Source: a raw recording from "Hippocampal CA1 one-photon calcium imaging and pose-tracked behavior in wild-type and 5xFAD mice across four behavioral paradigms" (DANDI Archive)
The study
The collection holds one-photon miniscope recordings from dorsal hippocampal CA1 of freely moving wild-type and 5xFAD mice in open-field and contextual fear tasks, some with saline or MK-801. It was made for asking how CA1 cells represent place, movement, objects and context across days, genotypes and treatments.

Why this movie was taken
It is one of many routine recordings, not chosen for what it shows. A 7-month-old wild-type male explores a round 98 cm arena with black, white and striped floor sectors, a week after a session on a plain floor; no drug is listed. GCaMP6s (AAV, CAG promoter) brightens as calcium rises in active neurons, seen through a GRIN lens. Left: fluorescence, fixed contrast. Right: local dF/F above each pixel's 30th percentile, diffuse background removed, black 0 to white +10.8%; field-wide changes show only on the left. The clip is 59.44 s, from 343 s into the session; 178 frames, about 0.33 s each, every one an average of 10 raw frames, so faster events are blurred. Pixels 2.53 µm; rigid motion correction; lossy compression leaves blocky texture. The animal is not visible; speed, rearing and floor zone come from separate behavioural video. The picture may be rotated or mirrored.

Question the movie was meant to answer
Which CA1 cells change their calcium signal, when, and is there any relation to the mouse's position, speed or rearing?

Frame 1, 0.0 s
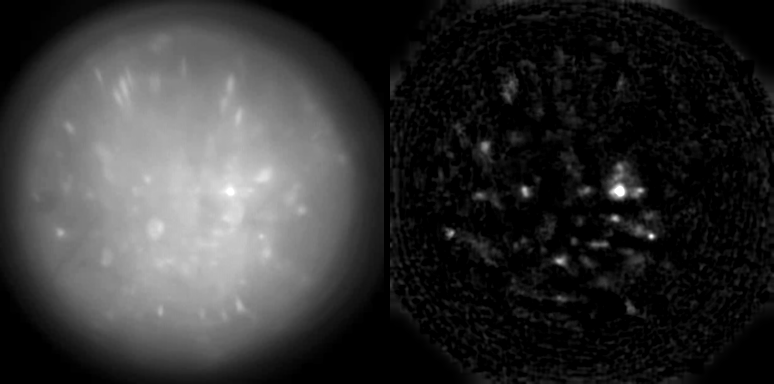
The neurons here lie in dorsal CA1, where densely packed pyramidal cells receive input from CA3 and entorhinal cortex, and local interneurons restrain their firing. From other work, many pyramidal cells fire mainly in particular places, so only a small fraction are active at once, while interneurons fire more continuously, often follow running speed and often lack the discrete calcium transients of principal cells [PMC10808551]. Spikes open voltage-gated calcium channels; GCaMP6s binds the calcium and brightens, then fades over a second to several seconds after a burst, so each transient is a smoothed trace that outlasts the firing. Because CAG is not neuron-specific, interneurons and possibly glia may also carry the sensor.

The recording asks which cells become active as this wild-type mouse explores a floor whose sectors differ visually, and whether that activity follows position, speed or rearing.

At this moment activity is sparse, and the behaviour record has the mouse by the wall and nearly still (about 2 cm/s). One cell, near the larger and less distinct of two round bodies, is well above its own baseline and is also conspicuous in the raw fluorescence; its surrounding haze is probably scattered light or out-of-focus neuropil and neighbours. A handful of other cells show weaker rises, while several bright in raw fluorescence are nearly dark in dF/F, so their brightness probably reflects resting calcium or sensor level. A single frame cannot show whether these signals are rising or decaying, so no spatial role can be assigned.

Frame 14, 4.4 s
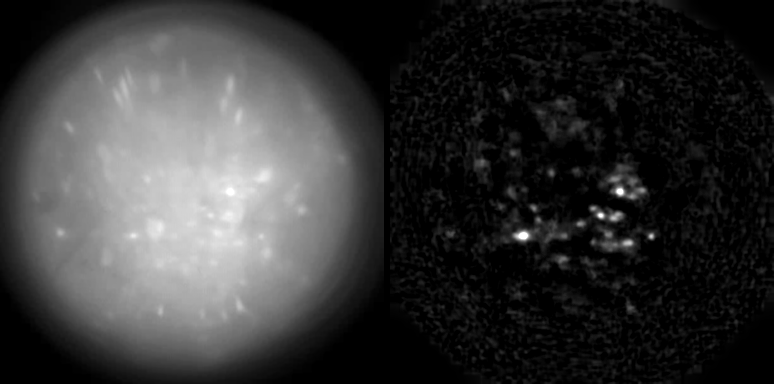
Activity passes to a partly different set of CA1 cells while the first cell stays active. A cell with no clear signal at the start, beside the smaller, better defined round body, rises from 1.3 s to a peak near 2.3 s and is conspicuous in raw fluorescence at once. Its dF/F looks flat only because it exceeds the display ceiling; the raw signal is already falling by 4.4 s, with a decay constant of about 4 s, so one strong burst followed by GCaMP6s decay is enough and continued firing is not needed. Several neurons just below the first cell switch on by about 1.3 s and persist, whereas a cell midway across the tissue, active at the start, has faded.

Around the first cell, discrete spots strengthen by 3.0 s and then weaken, so its haze came at least partly from active neighbours rather than scatter alone. Their closeness may reflect shared input or light mixing between cells. The mouse averages 2 cm/s until 2 s and 11 cm/s from 2 to 4 s, without rearing, so the first onsets fall at or just before the start of running. The staggered order would also fit place cells recruited along a path, and one pass cannot separate these.

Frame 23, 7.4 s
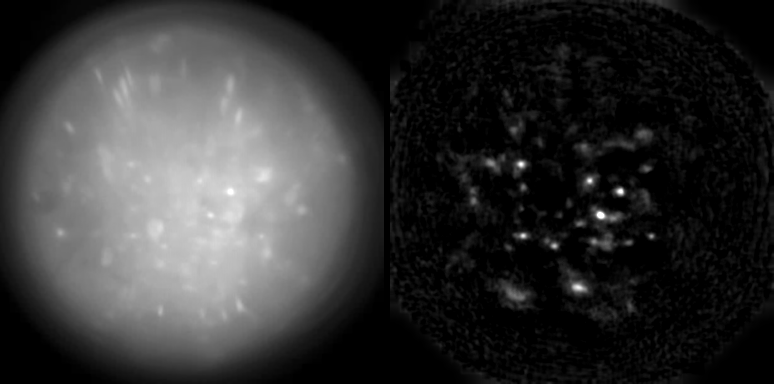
CA1 activity keeps passing between cells. The cell beside the smaller round body keeps fading at the rate set after its burst, with a decay constant of about 4 s, and stands out much less in raw fluorescence by 7.4 s, as expected if it stopped firing and GCaMP6s is releasing calcium. Meanwhile a cell farther up the same side is newly active at 5.4 s, strongest around 6.0 s and then weakening, while another, near the first cell, appears at 6.4 s and is still bright at 7.4 s.

In the group just below the first cell, one neuron dims by 5.4 s, then brightens sharply between 6.7 and 7.4 s, probably a second burst; the mouse is scored as rearing from 6.4 to 7.0 s, but one coincidence shows no link. Toward the lower edge, a compact source and a more diffuse patch also strengthen; the patch may be out-of-focus cells or neuropil.

The first cell outlasts its fading neighbours, so its signal is not simply theirs. It stays bright while the mouse runs at 8 to 11 cm/s and then slows to 2 cm/s, covering roughly 45 cm in all, so neither a simple speed code nor one small place field explains it easily. Slow sensor decay and repeated bursts could both prolong it.

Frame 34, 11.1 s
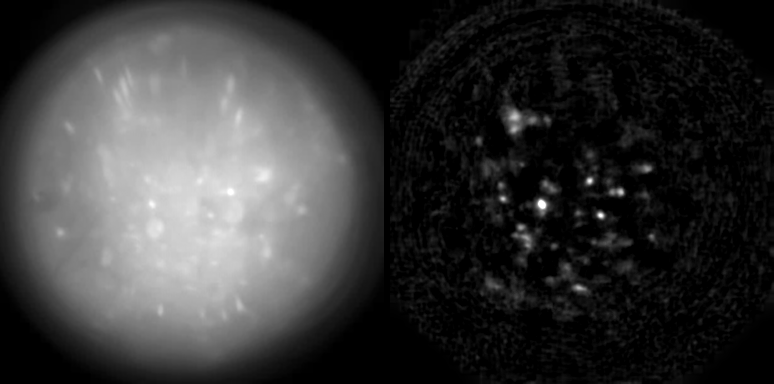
The active CA1 population turns over again, with a new neuron now the strongest. This cell, just above the smaller round body, shows no clear signal at 7.4 s, is weak from 8.4 to 9.1 s, then climbs steeply to a peak near 10.4 s, standing out in raw fluorescence too. The two-step rise suggests a few early spikes followed by a strong burst; by 11.1 s its raw signal is already falling. Before it peaks, a broad source farther up the same side strengthens from 8.1 s, peaks near 9.4 s and then dims, resolving into at least two spots; it is probably several partly out-of-focus cells.

Meanwhile the neuron below the first cell and the compact source near the lower edge fade slowly, consistent with reduced firing and GCaMP6s decay. The first cell also weakens as a close neighbour becomes distinct, which argues against constant tonic firing.

By 10.4 to 11.1 s, smaller sources appear around the new neuron. The new neuron begins while the mouse averages only 3 cm/s and peaks as it speeds up to about 13 cm/s. A handover that starts during slow movement is not well explained by rapid passage through place fields alone, though the 2 s speed means are coarse.

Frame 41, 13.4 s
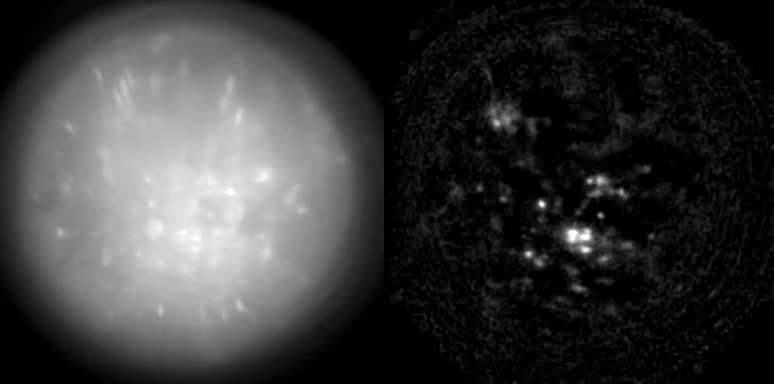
CA1 activity shifts abruptly to a tight cluster of cells between the two large round bodies. These cells show no clear signal at 12.8 s, rise together by 13.1 s, and by 13.4 s resolve into two intense sources with a weaker one below. All stand out in raw fluorescence while neighbouring landmarks stay in place, so tissue movement is an unlikely cause. More sources across the field begin together here than shuffled timing predicts, which suggests a shared excitatory drive, though frame averaging hides the spike order and scattered light may exaggerate the coupling inside the cluster.

A smaller group nearby begins earlier, strengthening from 12.1 to 12.8 s and then separating into two spots. Meanwhile the previously dominant neuron dims steadily, consistent with less firing and GCaMP6s decay. The broad source farther up also fades, but a partly different spot brightens there by 13.4 s, supporting several cells beneath that haze.

The raw haze around the cluster brightens too, probably from neuropil or out-of-focus neurons. The mouse averages about 10 cm/s along the wall over this period and is not scored as rearing by 13.4 s, so a burst during a long pause is less likely; overlapping place fields or the approach to a change in behaviour remain possible.

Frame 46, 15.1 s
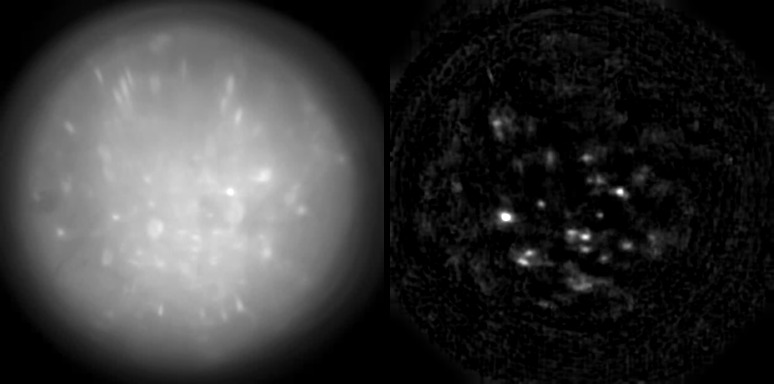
The clustered CA1 activity subsides while other neurons fire separately, as the mouse slows to about 3 cm/s and rears from 13.7 s on. The tight cluster stays strong to 13.8 s and then dims together, with its members still detectable at 15.1 s, as expected if the shared burst ended and GCaMP6s is slowly releasing calcium. The raw central haze peaks as rearing begins and then falls, so the earlier event probably included widespread neuropil or out-of-focus activity, although slow blood-volume change or brain shift during the postural change could contribute.

A new neuron lies beyond the smaller round body, on the side away from the cluster. It shows no clear signal at 14.1 s, appears at 14.4 s and becomes the strongest by 14.8 to 15.1 s, also standing out in raw fluorescence, consistent with a burst or continued spiking. The first cell, at the rim of the larger round body, had faded to about a third of the display range by 12.8 s and now brightens again at the same spot, so it fires in separate episodes rather than steadily.

In the smaller group, one spot fades while a different neighbour brightens, so nearby cells are not locked together.

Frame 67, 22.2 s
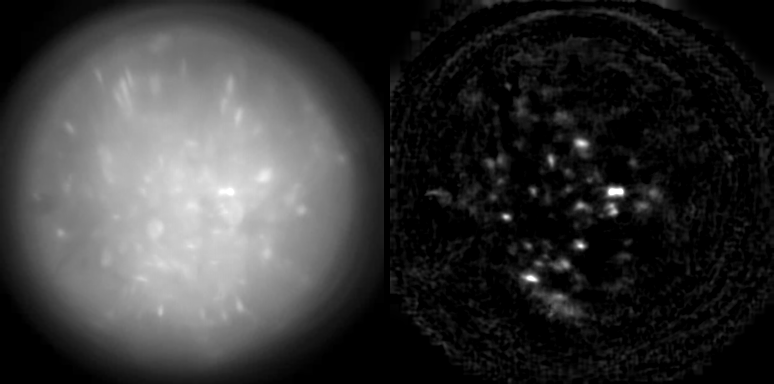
CA1 activity changes hands gradually, then several cells come on together by 22.2 s. The neuron beyond the smaller round body fades after 16.1 s with a decay constant of about 4 s, similar to other cells here, so its long tail alone needs no further spikes; a small rise from about 19.1 to 20.5 s does suggest renewed firing. The tight cluster and the smaller group beside it fade over the first few seconds, as their burst calcium clears. An elongated neuron higher up peaks near 15.5 to 16.1 s, fades, then partly returns. Another neuron is bright from 18.8 s and weak by 22.2 s.

The first cell, at the larger body's rim, stays active throughout. Between 20.8 and 22.2 s the same close neighbour that became distinct around 10 s fires again more strongly, forming a bright pair in raw fluorescence too. Over the same span an upper cell intensifies and a new source appears below the smaller group. Because these cells are scattered, light mixing cannot easily explain their joint rise, and more sources begin together than chance timing predicts. The mouse is moving slowly by the wall (about 3 to 4 cm/s) and is not scored as rearing, so neither running nor rearing accounts for it. Shared input remains plausible; a small optical shift could add to it, because the field's rim brightens in dF/F at 21.8 to 22.2 s.

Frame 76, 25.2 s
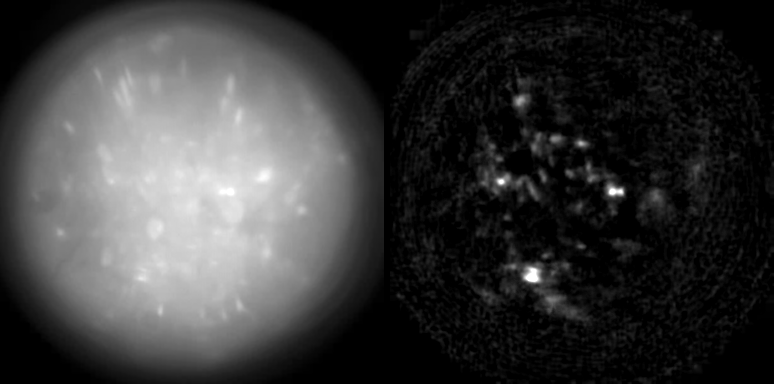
A joint burst recruits CA1 cells across the field within about 0.6 s, then activity ebbs unevenly. By 22.8 s the source below the smaller group becomes the strongest, while a compact cell on the far side of the field from the bright pair rises from almost nothing, with a neighbour and a hazy patch beside it. Several upper cells strengthen too, but the neuron beyond the smaller round body keeps fading. This wide separation favours shared excitatory drive over light mixing, extending the coordinated rise seen at 22.2 s; it is a larger co-onset than shuffled timing gives, and the recruited cells then decay over seconds as calcium does, which a focus shift would not produce. Spike order is unresolved.

Afterward the patch and many small sources fade over 2 to 3 s, consistent with reduced firing and GCaMP6s decay, while the compact cell outlasts its haze. The lower source changes from elongated to more compact, and raw fluorescence resolves adjacent spots by 24.2 s, so a neighbour has probably joined as the original neuron declines. The pair at the larger body's rim persists.

The burst comes while the mouse moves at about 4 cm/s by the wall without rearing, before it enters the centre at 23.5 s and speeds up to about 11 cm/s. A population burst in slow movement, as during brief pauses in other work, is therefore a candidate, but needs field-potential recording. By 25.2 s the raw central haze is brighter as the mouse runs, possibly neuropil or blood-volume change.

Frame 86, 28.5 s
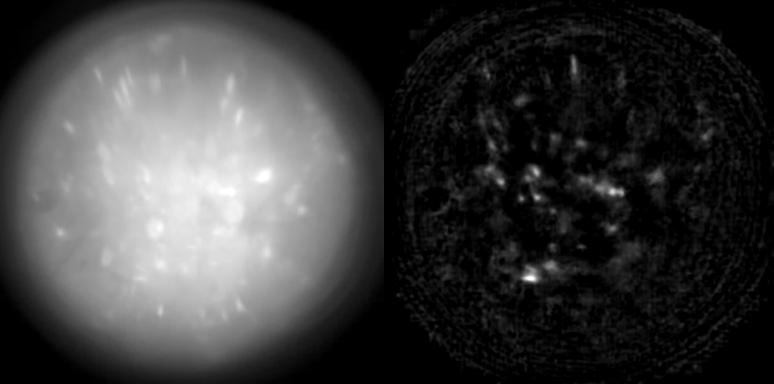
CA1 activity moves into new cells while a field-wide rise builds beneath it. Raw fluorescence climbs unevenly and is much brighter centrally by 28.5 s, continuing the haze seen at 25.2 s. Pooled neuropil and out-of-focus spiking is a likely source; blood-volume or focus changes could contribute, and background removal hides this component in dF/F.

The lower source weakens and narrows, while its immediate neighbour becomes distinct by 26.9 s, peaks near 27.2 s and then dims, supporting the earlier inference of two cells. The rim pair stays active but loses strength after 26.9 s, as expected if firing slows and GCaMP6s releases calcium. The compact cell on the far side also fades.

Inward of that cell, an adjoining pair strengthens from 26.9 to 27.9 s, with spots joining below by 28.5 s. Another neuron appears beneath the rim pair at 27.5 s, and sources alongside that pair brighten last. An elongated upper cell emerges from 27.5 s, although faint elongated neighbours there could reflect residual movement. The mouse keeps to about 10 to 11 cm/s, passing from the centre to the wall at 26.6 s, with no rearing scored. So rearing does not drive this turnover, and no large speed change accompanies it at the 2 s resolution; changing spatial input fits, untested by repeat visits.

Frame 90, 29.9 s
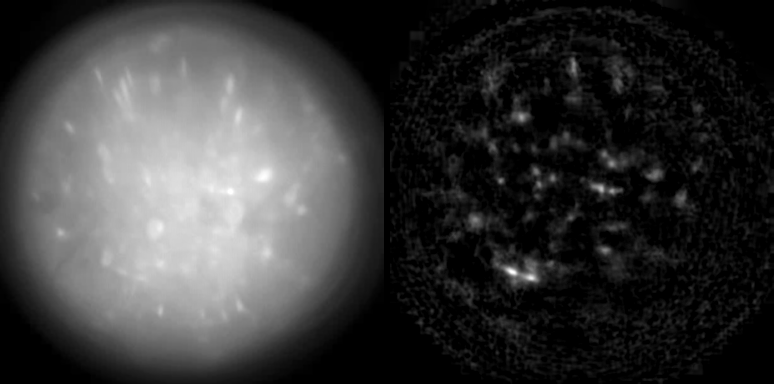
The field-wide rise reverses while local CA1 activity keeps changing hands, as the mouse rears by the wall (scored from 28.7 s). Raw central haze peaks at about 28.9 s, close to the start of rearing, and falls mainly after 29.2 s, as expected if pooled neuropil and out-of-focus firing subsides and GCaMP6s releases calcium. The postural change could also move the brain slightly against the lens: a dark patch near the field's edge becomes less distinct and the field's rim brightens in dF/F over the same period.

Below the smaller round body, a second source emerges beside the lower source by 29.2 s and is at least as bright by 29.9 s, with a thin streak in raw fluorescence too. This could be two neighbouring neurons firing, or one cell with an active process in focus.

At the larger body's rim, the outer part, which is the first cell, dims while the inner part persists, so these sources are not locked together. The adjoining pair on the far side weakens. Above it, one spot gives way to a neighbour by 29.6 to 29.9 s, and sources above the rim pair strengthen. This turnover continues as the haze falls, so common background change cannot fully explain it.

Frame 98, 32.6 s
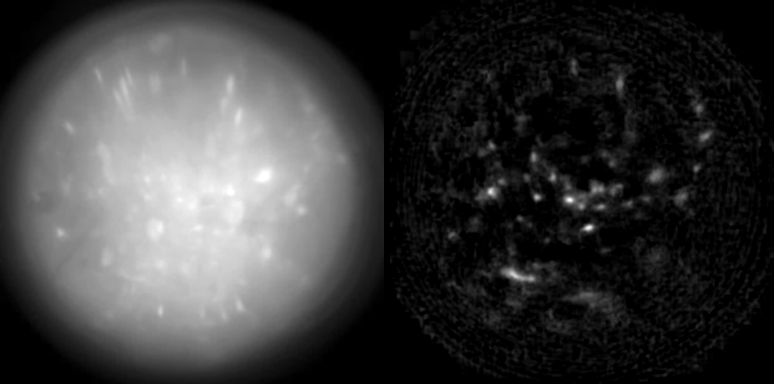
CA1 activity first passes through single cells, then shifts abruptly to a scattered group as the field-wide signal climbs again. Centrally, one neuron sharpens by 30.2 s and is joined at 31.2 s by a close neighbour that peaks near 31.6 s. Both are weaker by 32.2 s, so they probably fired in brief, staggered bursts.

Between 31.6 and 32.2 s, two neurons between the round bodies become intense. They lie in the region of the 13.4 s cluster, but the lower one is about 25 µm from the nearest strong cell of that cluster, more than a cell width, so this looks like different members of the local population. Another brightens across the field and a diffuse patch appears near the lower edge, while activity at the larger body's rim spreads into several spots. Raw central haze also rises, suggesting shared input with neuropil recruitment.

The lower pair merges into one curved streak during the same jump. This fits two neighbours plus a process, but a small focus shift could contribute, although the main landmarks hold position. The mouse runs at 10 to 13 cm/s through the centre without scored rearing and entered a black sector at 31.0 s, about 0.6 to 1.2 s earlier. Floor-related place input is therefore a candidate, from a single crossing only.

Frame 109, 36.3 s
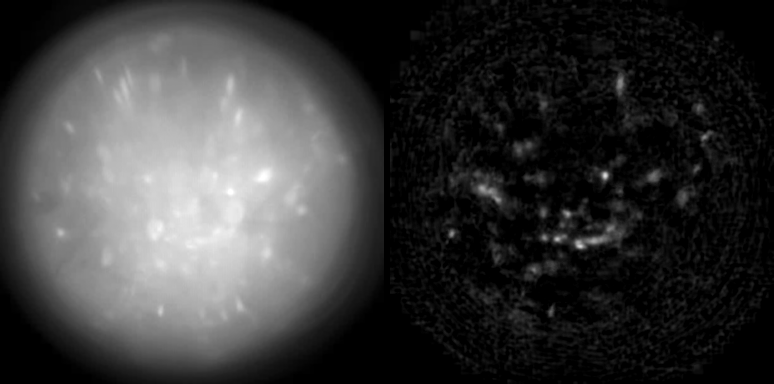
CA1 activity passes from the scattered group to single cells, then to a new band of sources. The neurons between the round bodies weaken by 33.9 s as their burst calcium clears. Below them, another emerges at 33.9 s, is strongest from 34.3 to 34.9 s and then dims, consistent with a short run of spikes. A compact neuron just above the larger body appears by 35.6 s and persists.

The lower curved streak fades slowly, while a rounder source lights at its end by 34.9 s and outlasts it, so a separate neuron probably lies there.

By 36.3 s a curved band and a row of spots strengthen beneath the larger body, from faint streaks at 35.6 s, and a broad patch appears across the field. The band is visible in raw fluorescence and could be adjacent neurons or an active process. Because raw central haze falls after 34.9 s, a focus or blood-volume change could also contribute. The mouse keeps running at 13 to 15 cm/s without scored rearing, so the haze is not a simple readout of speed, and the turnover goes on without a large speed change.

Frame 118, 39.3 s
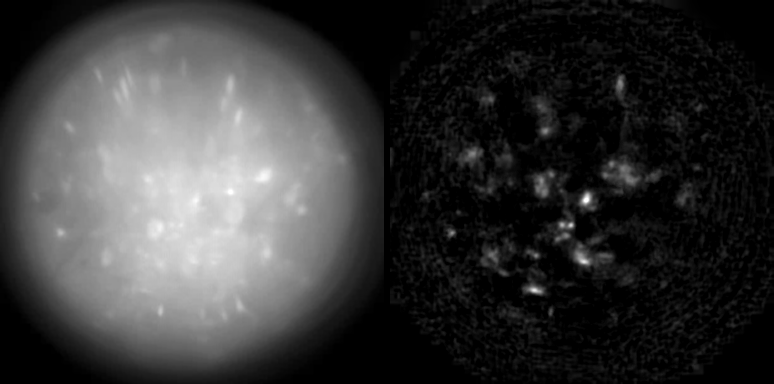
CA1 activity falls to a lull, then a new scattered group comes on almost together. The band and row of spots beneath the larger body fade gradually through 38.3 s, as does the patch across the field, consistent with slowing firing and GCaMP6s decay.

Between 38.3 and 39.0 s, a neuron between the round bodies becomes intense, with a tight pair of spots below it and separate sources toward the lower edge; the central neuron and the pair also stand out in raw fluorescence. Hazy groups appear above, and one of the upper spots joins only by 39.3 s. Raw haze does not rise comparably, so this looks more like recruitment of particular cells than a field-wide surge. The jump resembles those near 13 and 32 s, but the central neuron was not clearly active in either, so it is not simply the same ensemble returning.

An elongated upper cell stays active throughout, so it does not share this switch. A small focus shift could sharpen some sources, although landmarks hold position. The mouse runs steadily at 13 to 15 cm/s without rearing and crossed into the striped sector at 37.9 s, just before the group lit, so place or floor input is a better candidate than a speed change, though one crossing cannot establish it.

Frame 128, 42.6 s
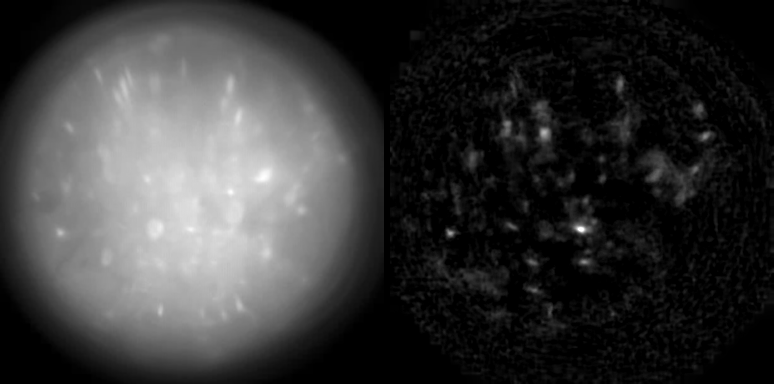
CA1 activity drains from the scattered group and then concentrates in one neuron between the round bodies. The central neuron and the tight pair below it dim from 40.0 s, consistent with a finished burst and GCaMP6s decay. As the central neuron fades, weaker adjoining spots become distinct by 41.0 to 41.6 s, so it probably masked active neighbours.

The new neuron, close to the fading pair, switches on at 40.3 s, stays moderate for about 2 s, then brightens sharply by 42.6 s and stands out in raw fluorescence. This two-step rise suggests a first few spikes followed by a stronger burst. Its onset comes just after the mouse enters the second black sector (39.9 s), and its second step falls within scored rearing (41.1 to 43.0 s); each happens only once here, so neither is evidence of tuning.

Across the field, the hazy group fades by 41.6 s while a broad patch farther outward builds and small sources light nearer the edge, probably a different set of partly out-of-focus cells or neuropil. An upper neuron persists and gains an active neighbour by 42.6 s. Raw central haze falls modestly after about 41.6 s, during rearing, so no field-wide surge accompanies this staggered handover.

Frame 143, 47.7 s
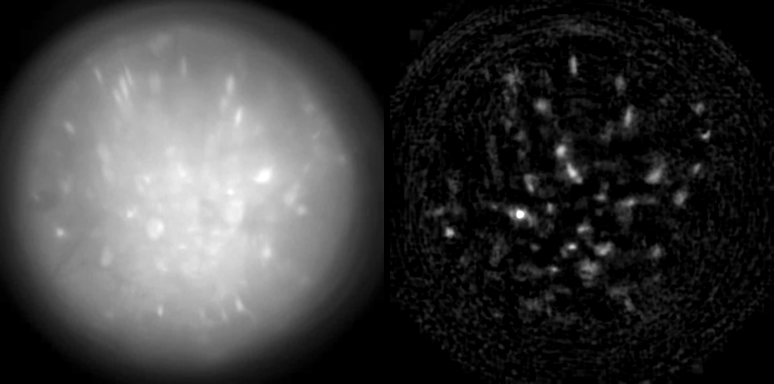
CA1 activity first drains from its dominant neuron, then switches to a broad, changing set of cells. The neuron between the round bodies stays strong to 43.7 s and dims by 45.0 s, at the rate expected if its burst ended and GCaMP6s is releasing calcium. An upper pair strengthens by 43.7 s and fades, while the diffuse patch across the field gives way to discrete spots, supporting active cells within that haze.

Between 45.0 and 46.0 s, many small sources appear together across the central field, including a short diagonal row, shortly after the mouse left the black sector and centre for the wall (44.2 to 44.4 s). Their spread favours shared excitatory input, but a small focus shift could sharpen several at once, since a dark, vessel-like line also becomes clearer. By 47.7 s they have diverged: a neuron at the outer side of the brighter round body, moderate since 46.0 s, surges and stands out in raw fluorescence, and two upper-central sources strengthen while others weaken. Focus alone poorly explains this divergence. Raw central haze also rises, probably from neuropil. The surge and the haze rise fall within scored rearing from 47.1 s, while mean speed is only about 7 cm/s, so running is not the obvious trigger; rearing is a candidate, either through neural drive or through brain shift.

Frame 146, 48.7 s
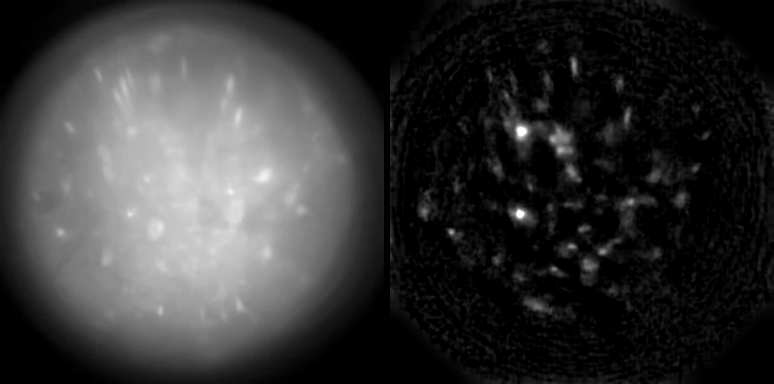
A new CA1 neuron fires strongly as the broad group recruited earlier thins out and the mouse is scored as rearing. This neuron lies well above the cell beside the brighter round body. It has no clear signal at 47.7 s, is faint at 48.0 s, bright by 48.4 s and intense by 48.7 s, and becomes distinct in raw fluorescence too. A rise spread over about a second suggests several spikes or a sustained burst. The cell beside the round body stays near its peak, so continued spiking or slow GCaMP6s decay could both apply.

Of the two upper-central sources, both weaken while a hazier patch lights just above them by 48.4 s, probably neighbouring cells. Sources across the field and toward its edge fade, but a patch near the lower edge strengthens. Raw central haze falls, consistent with ebbing neuropil activity, although its fall late in rearing could also follow the postural change. The image borders shift at 48.4 to 48.7 s, so brain motion may explain the faint elongated streaks near the new neuron, but not its large compact rise.

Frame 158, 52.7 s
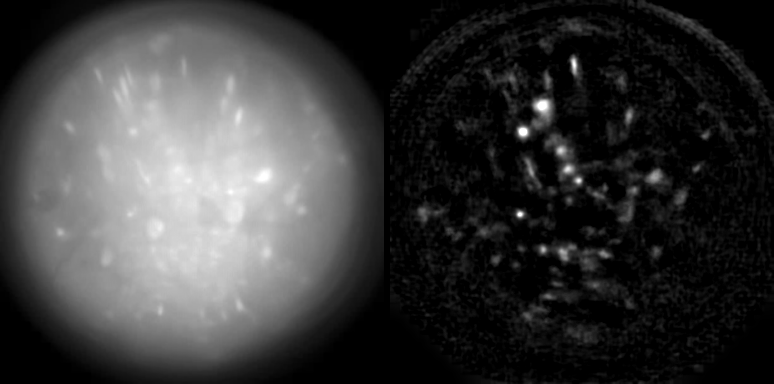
CA1 activity passes from two dominant neurons to a third, then to a chain of cells. The neuron beside the brighter round body shows a second raw peak near 50.0 s, a sign of renewed firing, and then dims steadily, consistent with reduced firing and GCaMP6s decay. The upper neuron keeps climbing, its raw signal about half as high again by 51 s as at 48.7 s, so it kept spiking before starting to decline. Just above it, another neuron appears by 50.0 s and climbs to a peak near 52.1 s; this slow build suggests repeated spikes rather than one burst.

Between the round bodies, a row of small sources strengthens by 50.7 s and largely fades by 52.7 s. The hazy upper-central patch also fades, but three discrete spots line up there by 52.7 s, visible in raw fluorescence too, supporting active cells within that haze.

Raw central haze rises again, probably from neuropil. A rim artefact at 52.1 to 52.7 s signals brain or focus shift, which could explain the thin streaks and the row of spots below, but less easily the staggered compact rises. The mouse moves at about 4 to 8 cm/s by the wall, with a brief rearing at 50.1 to 50.7 s. The two slow climbs outlast that rearing, so it cannot be their whole cause.

